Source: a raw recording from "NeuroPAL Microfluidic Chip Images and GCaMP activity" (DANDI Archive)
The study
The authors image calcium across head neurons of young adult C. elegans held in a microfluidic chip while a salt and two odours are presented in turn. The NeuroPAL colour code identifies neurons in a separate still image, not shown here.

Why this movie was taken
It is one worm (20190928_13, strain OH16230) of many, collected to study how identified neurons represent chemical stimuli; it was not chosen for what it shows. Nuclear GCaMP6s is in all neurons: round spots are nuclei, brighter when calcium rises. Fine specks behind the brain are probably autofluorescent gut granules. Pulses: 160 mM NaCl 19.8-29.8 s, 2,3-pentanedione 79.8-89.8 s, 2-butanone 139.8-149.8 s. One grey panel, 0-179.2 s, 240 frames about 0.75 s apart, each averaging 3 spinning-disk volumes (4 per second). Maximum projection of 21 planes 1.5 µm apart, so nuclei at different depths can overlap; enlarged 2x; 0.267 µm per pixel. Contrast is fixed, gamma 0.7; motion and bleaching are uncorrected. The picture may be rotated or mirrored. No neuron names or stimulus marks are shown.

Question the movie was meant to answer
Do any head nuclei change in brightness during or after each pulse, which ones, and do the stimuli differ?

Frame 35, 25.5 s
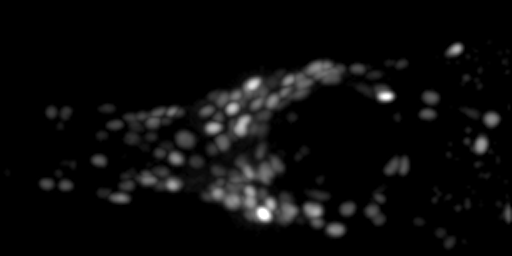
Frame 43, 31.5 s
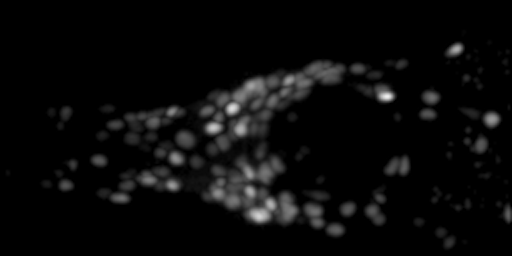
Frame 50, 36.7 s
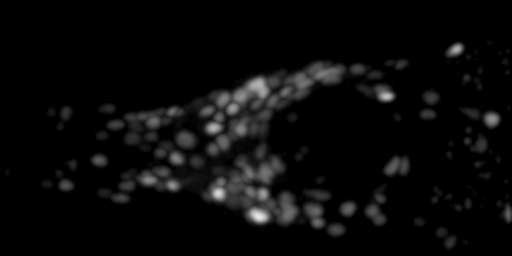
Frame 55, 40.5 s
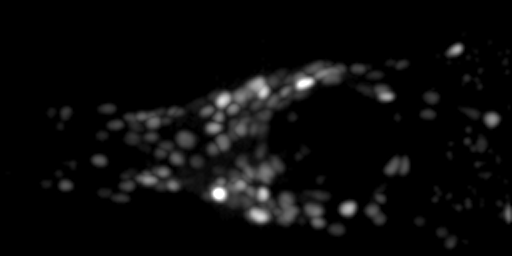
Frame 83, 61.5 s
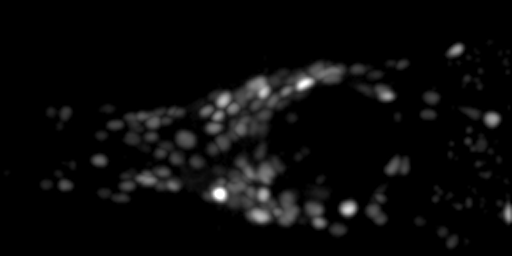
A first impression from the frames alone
A far-posterior cell is recruited about 4 s after salt and butanone but not after pentanedione. The cell is nearly invisible before each of these pulses, bright at 25.5 s and very bright at 148.5 s at the same position, and dim through pentanedione. It peaks during the pulse and drains slowly. Its delay and its distance from the nose make direct sensing unlikely. It is brighter to butanone than to salt. Candidates include a posterior head or body-cavity sensory neuron, or a cell reached by a slow or neuromodulatory signal (inference).

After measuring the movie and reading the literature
Rear head cell flashes during salt and butanone
In one worm, a normally quiet cell well behind the pharynx flashed twice, about four seconds into a salt pulse and again into a butanone pulse, but not during pentanedione; the flashes are real, but with one trial per chemical and no match in five other worms, that the chemicals caused them is only suggested.

A worm smells and tastes with its nose, so a cell lighting up far behind the pharyngeal bulb during a stimulus is worth a look. In this worm one nucleus-sized spot did so twice, and both of its two flashes fell inside pulses: half rise came 4.2 s after nominal salt onset and 4.8 s after butanone onset. It stayed within noise through pentanedione and was silent for the rest of the 179 s. The flashes have the same shape and place (correlation 0.99), while neighbours hold steady. The first reader's observation is right.

What is missing comes first. Each chemical was given once, in one order, with no buffer-only switch, name or depth. Sliding the cell's trace against the pulses still passes a loose locking score at 45 of 240 shifts, so timing alone does not prove a stimulus response. Five of 94 nuclei pass that score, against 0.72 for an average shift, but 11.5% of shifts do as well.

The most likely account, at about even odds, is indirect drive by the chemosensory response through an unreliable or state-gated path. The cell trails four fast nuclei by about 2-3 s, and several nuclei that answer all three pulses fire before it. Other cells are as late, however, and a small step appears at salt onset, before the main rise. Nothing here requires slow peptide signalling, and published dense-core-vesicle signals can be fast.

Network state is the main rival. At butanone a reversal-like group switches off just before the flash. State also shifts around salt, where two other nuclei fall by half. But those two fall similarly across pentanedione, and the reversal-like group switches off twice more, all without a flash. State may gate this cell; it does not by itself explain it.

Preference is not shown. One silent pulse may be a failure: AIA, driven through AWA, may answer only one of two identical pulses. That paper is the nearest known result; what remains is a new, unidentified posterior cell in one worm.

The maximum projection may overlay a granule on the resting nucleus, since the flash sits 1.0-2.8 px from the dim spot. Fold changes are therefore uncertain, though the flashes themselves are not explained by projection or averaging.

None of five other worms gave a clear match; the closest look-alike began two of its three bouts before the pulse. The record reports no responses and the source papers could not be opened. Naming the cell from the NeuroPAL still image and repeating pulses with buffer controls would settle it.

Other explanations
1. Motor- or network-state event, alone or gating the stimulus (30%). FOR: at butanone the reversal-like group (219,194), (305,82), (349,209) collapses and (426,113) rises 3.7-fold, half rise 2.4 s, before this cell. State also changes around salt: (431,97) falls 31.9 to 16.2 and (426,113) 35.6 to 15.5 between 15-18 and 27 s, and (386,96) rises from 18 s. AGAINST: the same pair falls similarly across pentanedione, and the reversal-like group switches off at 0-10 and ~63 s, with no flash either time.
2. Chance spontaneous transients (10-15%). FOR: n=2, chosen after the fact, 19% of shifts pass. AGAINST: none elsewhere; latencies within 0.6 s of each other.
3. Direct sensing of chemical, osmotic or flow change (5-7%). FOR: the early salt step. AGAINST: the main rise is late in both; pentanedione gives nothing, though one trial cannot exclude flow.
4. Granule, focus, movement or projection artefact (<3%). The film is a maximum projection of 21 planes and each frame averages 3 volumes. Projection can stack a dim granule on the nucleus (the 1.0-2.8 px offset suggests some of this) and hides depth, so it can distort fold change. It cannot readily produce two identical, smooth, 10 s flashes with steady neighbours. Averaging blurs timing by ~0.75 s, less than the 2-3 s lag. The excerpt of raw frames 163-882 of 962 hides firing before and after, so 'silent otherwise' covers only these 179 s.
5. Intestinal or other non-neuronal calcium (~5%). FOR: it lies among granules. AGAINST: size; no regular cycle.
6. Bleed-through from a neighbour (<3%). AGAINST: no other nucleus correlates above 0.52.

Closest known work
Nearest: PMC6894930 (opened by keyword). AIA interneurons respond to 10 s odour pulses; under AWA optogenetic drive they are unreliable, average >6 s late, and may answer first, second, both or neither pulse. Same: late, sometimes absent downstream responses. Differs, and left as new: an unidentified posterior cell, with salt and butanone answered and pentanedione not, in one worm.
PMC13661047 (opened by keyword): bacterial and buffer-only pulses; sensory clusters peak within 15 s, AVA/RME clusters respond latest. Same: late responses away from the sensory layer. Differs: stimulus; no such cell in the passages read.
PMC13690342 (opened by keyword): NeuroPAL imaging of 1-octanol; at least 11 sensory neurons respond. Same method, different stimulus; no such cell in the passages read.
PMC10632145 (opened by keyword): propagation atlas; variable responses, some unc-31 dependent and fast. Differs: optogenetic input.
PMC13246447 (opened by keyword): butanone behaviour, imaging with octanol and diacetyl; freely moving worms, head-steering neurons.
PMC12637446 (opened by keyword): head-fixed chemical stimulation; no such cell in the passages read.
PMC7081613 (opened by keyword): head neuron positions only.

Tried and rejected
- Granule drifting into view: rejected by the identical flashes and steady neighbours.
- Firing equally often outside pulses: no such events in 179 s.
- Pure locomotor-state readout: not excluded, but similar state changes at pentanedione and at 0-10 and ~63 s bring no flash. My earlier statement that no state change accompanies salt was wrong and is withdrawn: two B-like nuclei fall there.
- Shift test for pulse locking: this cell 45 of 240 shifts pass; all nuclei 5 of 94 against mean 0.72, reached in 11.5% of shifts. Suggestive, not significant.
- Homologue search in 5 movies: only (438,224) in rec_16006548 matches by trace among posterior cells, and 2 of its 3 bouts start before the pulse. In rec_16006535 (494,245) and (469,234) rise with butanone and salt but not pentanedione, yet also drift between pulses.
- Searches for a posterior-cell salt or odour response found nothing relevant.

